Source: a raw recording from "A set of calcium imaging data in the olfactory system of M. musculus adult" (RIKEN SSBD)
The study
In vivo two-photon GCaMP imaging (Olympus FV1000) of the adult mouse olfactory system, from sensory neurons to mitral/tufted cells. The collection was made to compare activity during nasal airflow (natural breathing, artificial sniffing or continuous flow) and during odors at several dilutions.

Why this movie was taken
It is one odor trial of many, in a tracheotomized mouse. GCaMP3 (brighter when calcium rises) reports mitral/tufted cells, inferred to be dendrites in olfactory bulb glomeruli. Odor: octylamine 1:100 (inferred from the file label) for 12 s; onset was not recorded and is inferred at about 55 s. Artificial sniffing is inferred at one cycle per 0.6 s, about 5-6 frames. Both panels show the same 481 x 24 µm strip, 0.66 µm per displayed pixel. Top: fluorescence, fixed contrast. Bottom: dF/F against the 48-53 s mean; black no change, red to yellow to white increase, blue to cyan decrease. 256 frames, each the mean of 3 scans, 0.109 s apart, cover 48.0-75.9 s of an 81 s recording. The dF/F is blurred by 4 µm; detector offset, motion and bleaching are uncorrected. No breathing trace is available.

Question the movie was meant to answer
Does calcium in different parts of the strip change around the odor period, and if so where, when and in which direction?

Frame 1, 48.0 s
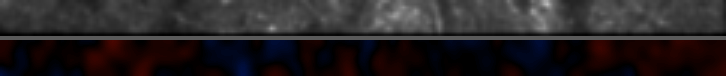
This strip crosses the input layer of the olfactory bulb, where mitral and tufted cells send dendritic tufts into glomeruli. In the mouse, each glomerulus gathers axons from sensory neurons sharing one odorant receptor. Those axons release glutamate onto the tufts, while periglomerular and short-axon cells inhibit both terminals and tufts, so an odor can excite some glomeruli and suppress others. Sensory neurons also respond to airflow pressure, so artificial sniffing alone can drive rhythmic input before any odor arrives. GCaMP3 reports the resulting calcium entry in the tufts, though it smooths fast spiking. The trial asks which dendrites octylamine, an amine, adds to or subtracts from this airflow-driven activity.

The dendrites are now in their pre-odor state, about 7 s before the inferred onset. Resting GCaMP3 signal is uneven, with two brighter, finely textured patches of neuropil separated by dimmer tissue. These are probably densely labelled tufts in different glomeruli, but resting brightness mixes expression and dendrite density with calcium, so it does not show that they are more active. Calcium sits close to its baseline mean everywhere: weak rises and falls alternate along the strip without following the bright patches. They could be sniff-linked or spontaneous activity, but noise or slight tissue motion would look the same in one frame.

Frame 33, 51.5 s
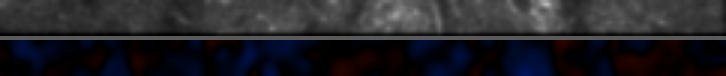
The tufts stay in their pre-odor state, and no part of the strip makes a lasting move away from baseline. Weak rises and falls keep changing place. The compact bright neuropil patch, for example, goes from slightly below its mean to slightly above it between about 49 and 50.5 s, and is below again by 51.5 s, while resting fluorescence keeps the same pattern.

Most of this flicker cannot be told from noise, but averaging over cycles brings out a faint rhythm of roughly 1% at 0.6 s, the inferred sniff period, in the dim tufts at one end of the strip and in those beside the compact patch. Repeat trials show the same rhythm before odor, clearest beside the patch. Airflow alone is known to lock mitral and tufted cell calcium to the sniff (PMC7378796), so this is probably airflow-driven input held in check by local inhibition, although sniff-linked tissue motion could add to it. Because this interval lies within the baseline window, values near zero are partly built in; they do not mean the cells are silent. What it does give is the size of fluctuation a later odor response must exceed and outlast.

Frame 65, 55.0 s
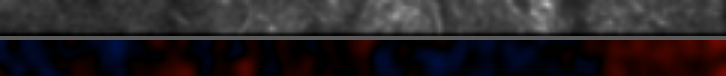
The tufts at one end of the strip, beyond the dark gap bordering the compact bright patch, have begun to gain calcium together. This is the first change to outlast the baseline flicker. They sat near their mean at 53.3 s, rose weakly across the segment by 53.8 s, were clearly up by 54.5 s and remain raised, slightly less, at 55.0 s. The rise fills roughly 80-100 µm and stops near the gap, as expected if dendrites in one glomerulus share excitation from the same receptor-specific axons, with glutamate driving spikes and calcium entry.

The rest of the strip still flickers around baseline and resting texture is unchanged, which argues against a field-wide brightness change, though local focus drift is possible. The rise starts about 1 s before the inferred odor onset. Either octylamine arrived earlier than inferred, or this is airflow-driven or spontaneous activity; persistence and return to baseline should help separate these.

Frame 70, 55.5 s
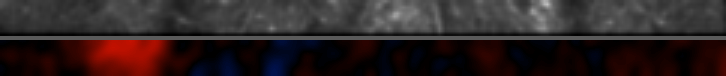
A different group of tufts, in dim neuropil near the opposite end of the strip, is abruptly gaining calcium, well beyond any earlier fluctuation. They were near baseline through 55.3 s, showed at most a weak rise at 55.4 s and were strongly up by 55.5 s across about 50 µm, within the size range of a mouse glomerulus. Raw fluorescence brightens there too while neighbouring texture holds still, so tissue motion is an unlikely cause.

A rise this sudden and confined suggests a synchronous volley from sensory axons sharing one receptor, probably amplified by bursting external tufted cells and dendritic excitation within the glomerulus. The timing fits octylamine arriving with a sniff near the inferred onset, but one frame cannot exclude a spontaneous burst.

The earlier riser beyond the dark gap had largely faded by 55.1-55.2 s and is only weakly raised now, so it looks more like a brief pre-odor fluctuation than a sustained odor response.

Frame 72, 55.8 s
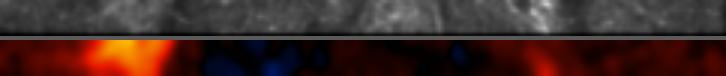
The first-responding tufts are still loading calcium, so their input has outlasted a single frame. The dF/F climbs steeply by 55.7 s and more slowly by 55.8 s, and raw fluorescence brightens with it. The strong rise still spans about 50 µm and ends fairly sharply on the inner side, as expected if a single glomerulus's dendrites share input. All this falls within about one inferred sniff cycle, so the climb may reflect continuing spikes, slow GCaMP3 kinetics or both. The weaker rise on the outer side could be neighbouring dendrites or scattered light.

A second site is now rising: the compact bright patch, weakly at 55.7 s and clearly across about 20 µm at 55.8 s. Its texture stays in place, so this is probably a later or weaker odor input rather than tissue motion.

Between the two, neuropil nearer the first responder stays slightly below baseline. Lateral inhibition could do this, but the dip is still close to flicker size.

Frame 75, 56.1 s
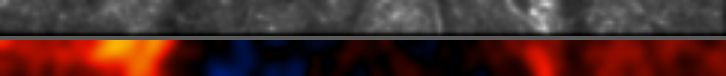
The first-responding tufts have stopped gaining calcium and hold a plateau, with dF/F high but nearly level from 55.8 to 56.1 s. Recruitment has moved outward instead: the dim neuropil on their outer side strengthens from 55.9 s and is clearly raised across roughly 55 µm. Its separate, later climb favors neighboring dendrites, perhaps of another glomerulus with weaker or slower input, over scattered light from the first.

The compact bright patch stays raised in every frame while its texture holds still, further evidence of real calcium entry.

Beyond the dark gap, the tufts stay only weakly raised through 56.0 s, then rise together across about 90 µm at 56.1 s, with raw fluorescence brightening too. The same segment rose weakly before odor, so background activity is possible. However, this rise already exceeds that one and comes about one inferred sniff after the first response, as delayed octylamine input would. One frame cannot establish sniff-locking.

The dip inside the first responder persists but shifts in shape; weak lateral inhibition remains possible.

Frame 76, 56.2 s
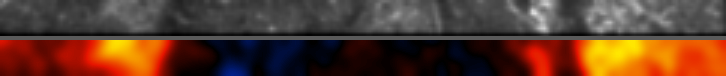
The tufts beyond the dark gap now fire a strong, synchronous response. In one 0.11 s frame their calcium jumps from a weak rise to a level matching the first responder, and raw fluorescence brightens so that fine dendritic texture stands out. This far exceeds their pre-odor rise, so octylamine input is likely, although a spontaneous burst is still possible in a single trial. Repeat trials favor odor: there too these tufts surge about 0.6 s after the first responder.

Calcium is highest in the 45 µm or so nearest the gap and lower across the outer 50 µm, perhaps because two glomeruli are involved or one is unevenly sampled. The gap itself rises only weakly, by about 13%, probably from light spreading from both neighbors, which argues against a field-wide artifact.

The jump follows the first response by about 0.65 s, roughly one inferred sniff. These tufts may have needed a second inhalation to reach burst threshold, probably with external tufted cells helping. The first responder is near its plateau, the compact patch stays raised, and the neuropil between them remains slightly below baseline, still compatible with weak lateral inhibition.

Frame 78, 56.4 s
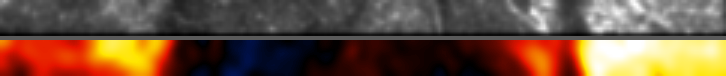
A second step of excitation now runs through several glomeruli at once, as a second sniff carrying octylamine would produce. The tufts beyond the dark gap keep loading calcium and overtake the first responder: their dF/F climbs steeply to 56.3 s and reaches the top of the display range near the gap by 56.4 s, while the raw texture brightens in place. The outer half, which lagged at 56.2 s, largely catches up, so the whole 95 µm or so probably shares one drive; this weakens the earlier two-glomerulus suggestion without excluding it.

The first responder leaves its plateau too, jumping from about 47% to 70% above baseline between 56.1 and 56.4 s. Its outer neighbor and the compact patch also climb by half or more, and a weak rise appears in the dim neuropil beside the patch. The two steps of the first responder are about 0.65 s apart, so slow GCaMP3 decay probably lets successive volleys add up, although one repeat cannot establish sniff-locking.

Neuropil just inside the first responder remains slightly below baseline but does not deepen as excitation grows, so the case for lateral inhibition gets no stronger.

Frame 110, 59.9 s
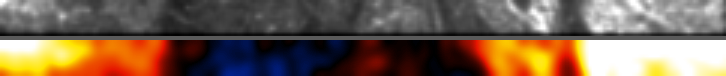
The tufts have moved from a fast onset into a sustained odor state in which every responding group pulses at the sniff period. Calcium rises and falls about every 0.6 s beyond the dark gap, in the first responder, in the compact patch and beside it, so each inhalation probably delivers a fresh receptor volley that GCaMP3 smooths only partly. Repeat trials pulse alike.

The slow trends differ between groups. Beyond the gap, dF/F sits near the display ceiling, but raw fluorescence shows a peak near 57-57.5 s and then a slight decline. The first responder falls back from its 56.4 s peak by about a third and then pulses around a slowly falling level, perhaps through adaptation or local inhibition. Its outer neighbor climbs steadily to 59.5-60 s and overtakes it near 57.6 s, strengthening the case for a separately driven glomerulus.

A further group beside the compact patch, on the side away from the gap, is weakly raised from about 56.4 s, clear by 57.2 s and rises until about 59.5 s across roughly 30 µm, inside a sharp oblique edge that is probably a glomerular border.

The dip inside the first responder has grown since about 56 s to roughly 4% below baseline across 100 µm. Octylamine repeats show it in the same place, so random drift is unlikely. Lateral inhibition is plausible, though odor-evoked blood flow (PMC6405955) or slight focus change could also dim this neuropil.

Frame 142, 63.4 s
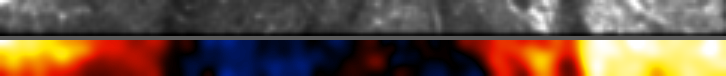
The responding tufts are adapting at different rates while octylamine is probably still present, since the inferred 12 s odor period runs to about 67 s. All groups keep pulsing about every 0.6 s, so inhalation still paces their input. The first responder loses most: its dF/F drops quickly at 60.2-60.4 s and by 63.4 s averages about half its 59.9 s level or less, rising and falling by a third or more of that with each pulse. Its outer neighbor loses about a third but stays strongly raised, so the two now clearly differ in time course, as separate glomeruli could.

Beyond the dark gap, calcium declines by roughly a fifth, and the group beside the compact patch loses about half, while the patch itself holds. Sensory-neuron adaptation and periglomerular inhibition of axon terminals could both contribute; uniform bleaching would not produce such unequal losses.

The broad dip deepens slightly to about 5%, and weak dips appear near the oblique border. It does not shrink as the first responder fades, so any lateral inhibition need not come from that glomerulus. Central neuropil has moved about 1 µm along the strip, too little to dim 100 µm of tissue by itself, but a linked focus change or blood-flow effect remains possible.

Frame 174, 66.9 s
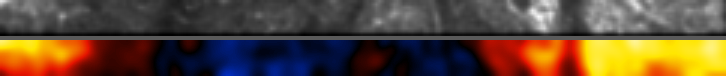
The first-responding tufts have now lost nearly all their odor-driven calcium, although octylamine is probably still present until about 67 s. Their dF/F slides down through small pulses to just above baseline by 66.9 s. Their outer neighbor loses only about a quarter on average and swings widely with each 0.6 s pulse, behaving like a separate glomerulus whose input persists.

Beyond the dark gap, calcium slides gradually from near the display ceiling across the whole segment while still pulsing in step, and the group beside the compact patch weakens too. The compact patch itself roughly holds. Such unequal decay suggests glomerulus-specific adaptation, probably in sensory neurons, through presynaptic inhibition of their terminals, or both. In anesthetized mice, glomerular habituation to a 30 s odor was attributed mainly to the sensory neurons (PMC4585128).

The broad dip stays near its greatest depth, about 5%, while excitation wanes, so its inhibition, if real, does not simply track the strength of the visible responders; slow focus drift remains an alternative.

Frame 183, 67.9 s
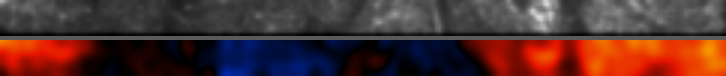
The excited tufts are now losing calcium together, as expected if octylamine has just left the airflow. Beyond the dark gap, the regular 0.6 s pulses end: one last peak comes at 67.3 s, as high as those just before it, and then calcium falls at every frame to a moderate level by 67.9 s, when the next pulse was due. The outer neighbor of the first responder peaks once more at 67.5 s and then drops by half; the compact patch weakens too, and the first responder's small remnant nearly vanishes.

Earlier losses were gradual and differed between sites, so this near-synchronous drop suggests a shared loss of receptor input rather than separate adaptation. The 67.3 s peak was probably the last odor-carrying sniff for these tufts, with the fall then reflecting fewer spikes and calcium clearance, slowed by GCaMP3 unbinding. Texture stays in place while the tufts dim, arguing against motion.

The broad dip neither rebounds nor clearly deepens. Inhibition could outlast excitation briefly, so this does not yet separate it from slow drift.

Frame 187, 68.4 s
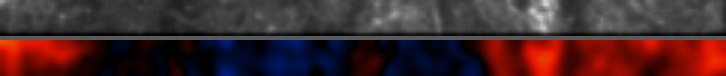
The tufts beyond the dark gap keep clearing calcium without being re-excited. Their dF/F steps down at nearly every frame and more than halves between 67.9 and 68.4 s, while raw fluorescence dims with its texture in place. The fall has outlasted one inferred sniff cycle with no new pulse, which strengthens the case that effective octylamine input to these tufts has ended. Their signal halves about every 0.3 s. In cultured heart cells, transients reported by GCaMP3 decay over about 0.2 s (PMC4630588), so firing here has probably dropped sharply, with calcium clearance or a few residual spikes setting the pace. Small areas, including the end farthest from the gap, stay higher, perhaps dendrites with more residual activity.

The other groups let go more slowly. The first responder's outer neighbor and the group beside the compact patch give a small pulse at 68.0-68.1 s and then slip, and the compact patch declines only slightly, so it now exceeds most of the tissue beyond the gap. The near-synchronous drop therefore fits only the start of the decline; lingering receptor input or persistent firing could explain the slower sites.

The broad dip flickers in shape but neither rebounds nor deepens clearly.

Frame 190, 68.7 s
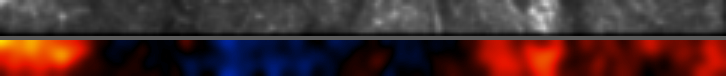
Two groups of tufts keep pulsing while the tufts beyond the dark gap keep clearing calcium. The first responder's outer neighbor jumps at 68.6 s and edges higher by 68.7 s, with raw fluorescence brightening slightly in place. The group beside the compact patch, within its oblique border, also strengthens at 68.6 s and then holds. This pulse comes about 0.6 s after the small one at 68.0-68.1 s and is larger, so both groups have kept the sniff rhythm they showed during odor. The sites lie over 250 µm apart yet rise in the same frame, so they probably share a trigger, such as a sniff, rather than a local burst.

Residual octylamine may still drive the more sensitive glomeruli but not the tufts beyond the gap, which dim further, though more slowly. Airflow-driven input, already faintly visible before odor, or post-odor rebound could do the same, and this pulse cannot separate them.

The compact patch roughly holds, the first responder stays near baseline, and the broad dip does not deepen with the new excitation.

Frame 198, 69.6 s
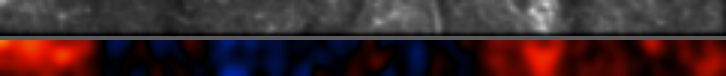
The two persistent groups are pulsing together at the sniff rhythm. The first responder's outer neighbor and the group beside the compact patch both lose calcium through 69.0 s, climb again at 69.1 s and peak at 69.2-69.3 s, then fall by 69.6 s. This peak follows the last by about 0.6 s and is as high, so each pulse is probably one sniff-driven volley.

The pulses are several times larger than the faint sniff-period rhythm of the same groups before odor, so airflow alone seems insufficient unless the odor has left these glomeruli more excitable. Octylamine lingering in the nose or delivery line is the simpler explanation. Body breathing through the tracheotomy could also shift focus rhythmically, but lateral texture holds still.

The compact patch pulses little, and tufts beyond the gap fade slowly without clear re-excitation. The broad dip has shrunk to roughly half its late-odor depth since about 68.7 s. Bleaching does not recover, so the dip looks tied to the odor period: fading lateral inhibition fits, as would a relaxing blood-flow or focus change.

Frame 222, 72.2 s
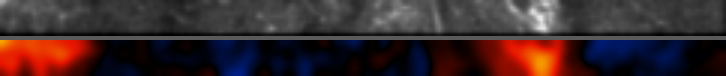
The tufts beyond the dark gap have finished clearing their odor response, and those nearest the gap now sit below baseline. The small remnant there fades through 71.3 s, and by 72.2 s a dip of about 5% covers roughly 60 µm, while the far end returns almost to its mean. Post-burst hyperpolarization or lingering periglomerular inhibition could silence firing that was part of the baseline. Uniform bleaching is unlikely, since the broad dip elsewhere is recovering, and repeat trials show the same late undershoot; bleaching confined to these strongly excited tufts or focus drift could still contribute.

The first responder's outer neighbor and the group beside the compact patch go on pulsing about every 0.6 s, each swinging by a third or more from cycle to cycle around a strongly raised and a weakly raised level, respectively. The compact patch rises slowly after 71 s, with only small pulses. This persistence about 5 s after the inferred odor end could come from adsorbed octylamine still released into each sniff; self-sustained bursting alone would not be expected to keep two distant glomeruli in step.

The broad dip is about half recovered and holds near 2-3% below baseline.

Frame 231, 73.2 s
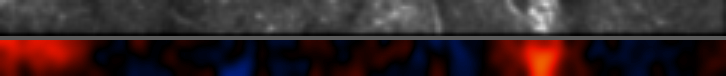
The two persistent groups are still pulsing together. The first responder's outer neighbor peaks near 72.3 s, sags by 72.6 s, rises at 72.8-72.9 s to a slightly lower peak and falls clearly by 73.2 s. The group beside the compact patch follows the same course, rising at 72.2 and 72.8 s and sinking between. The 0.6 s spacing has now run for many cycles, in step at two distant sites, which strongly favors sniff-driven volleys. The outer neighbor's pulses ride on a slowly falling level, as expected if residual octylamine thins; those beside the patch are nearly constant, so the 73.2 s low is a trough rather than an ending.

The compact patch declines slightly by 73.2 s with only weak pulses, perhaps because sustained firing or slow clearance hides the rhythm.

Beyond the gap, the post-response dip flickers and is shallower at 73.2 s, a change too small and brief to read as recovery. The broad dip is patchier and continues the slow return toward baseline that began after odor offset, as fading inhibition or a relaxing blood-flow or focus change would produce.

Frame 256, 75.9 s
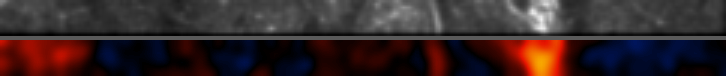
The late-active sites now differ in trend while still sharing the sniff rhythm. The first responder's outer neighbor gives lower pulses about every 0.6 s, at 73.5, 74.1, 74.7 and 75.3 s, with its troughs sinking too, as thinning octylamine would predict. The group beside the compact patch pulses with it at a nearly steady size. The compact patch dips at 73.6 s, jumps at 74.0 s and stays strongly raised. Such different trends suggest that glomeruli differ in odor sensitivity or in self-sustained firing.

Beyond the gap, the dip persists at about 3%, mostly near the gap. Uniform bleaching cannot explain it, because the broad dip elsewhere has now returned to about baseline; silenced baseline firing or local bleaching of these strongly driven tufts could.

The broad dip completes its recovery by 74.5-75.0 s. A small ripple remains, lowest when the outer neighbor peaks and highest when it is weak, and repeat trials show the same opposition after odor. Sniff-paced lateral inhibition would produce this, but at well under 1% so could sniff-paced motion. A narrow bright oblique line edging the central bright neuropil also rises after 74.0 s, as in repeat trials, so it may be a slowly responding process or reproducible tissue displacement rather than random drift.

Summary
Mitral/tufted dendrites sharing a glomerulus receive glutamate from sensory axons with the same odorant receptor, while local inhibitory cells restrain both; GCaMP3 reports the resulting calcium. Before odor, tufts flickered around baseline with a faint rhythm of about 0.6 s, apart from a brief weak rise beyond the dark gap at 54.4 s. At 55.5 s the first responder loaded calcium abruptly; its outer neighbor and the compact patch followed within about 0.3 s. Tufts beyond the gap surged at 56.2 s, one sniff later, as the first responder stepped up again. A group beside the patch rose from about 56.4 s to 59.5 s. Throughout the odor all these groups pulsed about every 0.6 s, so inhalation probably paced their input. The first responder had nearly returned to baseline by 66.9 s while its neighbor stayed high, so adaptation or inhibition probably differs between glomeruli. Beyond the gap, pulses ended at 67.3 s and calcium fell with a half-time near 0.3 s, consistent with loss of odor input, then dipped slightly below baseline from about 71.5 s. The outer neighbor and the group beside the patch kept pulsing to the end. Neuropil inside the first responder dimmed by up to about 6% from odor onset and recovered after odor.

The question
Largely answered for where, when and in which direction. Calcium rises in the first responder from 55.5 s, outer neighbor and patch from 55.7-55.9 s, tufts beyond the gap from 56.1-56.2 s, and the group beside the patch from about 56.4 s. The frames at 55.8, 56.4 and 63.4 s, against 48.0 s, show this best; 67.3-68.4 s shows the fall beyond the gap. Three repeat octylamine trials give the same sites and nearly the same order. The dF/F display saturates beyond the gap, but raw fluorescence there is hardly clipped and shows the pulses. Fluorescence decreases in the broad dip (about 56-74 s, deepest at 66-68 s) and later beyond the gap (from about 71.5 s). Both repeat across trials, so bleaching of the whole field or random drift does not explain them, but blood flow or reproducible focus change could. With inferred onset, no breathing trace and no blank-air control, the movie cannot prove that octylamine rather than the change in airflow caused these responses.

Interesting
1. The first responder fades during the odor while its immediate outer neighbor stays strong (63.4-66.9 s). This could mean receptor-specific adaptation or selective presynaptic inhibition. I am sure of the difference, unsure of the cause. Imaging sensory terminals and tufts together, with and without GABA-B blockade, would test it.

2. Groups over 250 µm apart pulse together about every 0.6 s during the odor and for 8 s after its inferred end, several times more strongly than before it. Sniffs may be delivering lingering octylamine, or airflow may drive sensitized glomeruli. Confidence is high for the shared rhythm, moderate for sniff-locking, since no airflow was recorded. Recording airflow and odor concentration while changing the sniff rate would test this.

3. The broad dip starts with the odor, stays near its deepest as the first responder fades, and recovers over about 6 s afterward; a small ripple then runs opposite to the outer neighbor's pulses. Other mitral/tufted glomeruli are suppressed by odor in awake mice (PMC11908152), so lateral inhibition is plausible; confidence is moderate. A calcium-independent label with motion correction, then silencing short-axon cells, would separate it from blood-flow or focus effects.

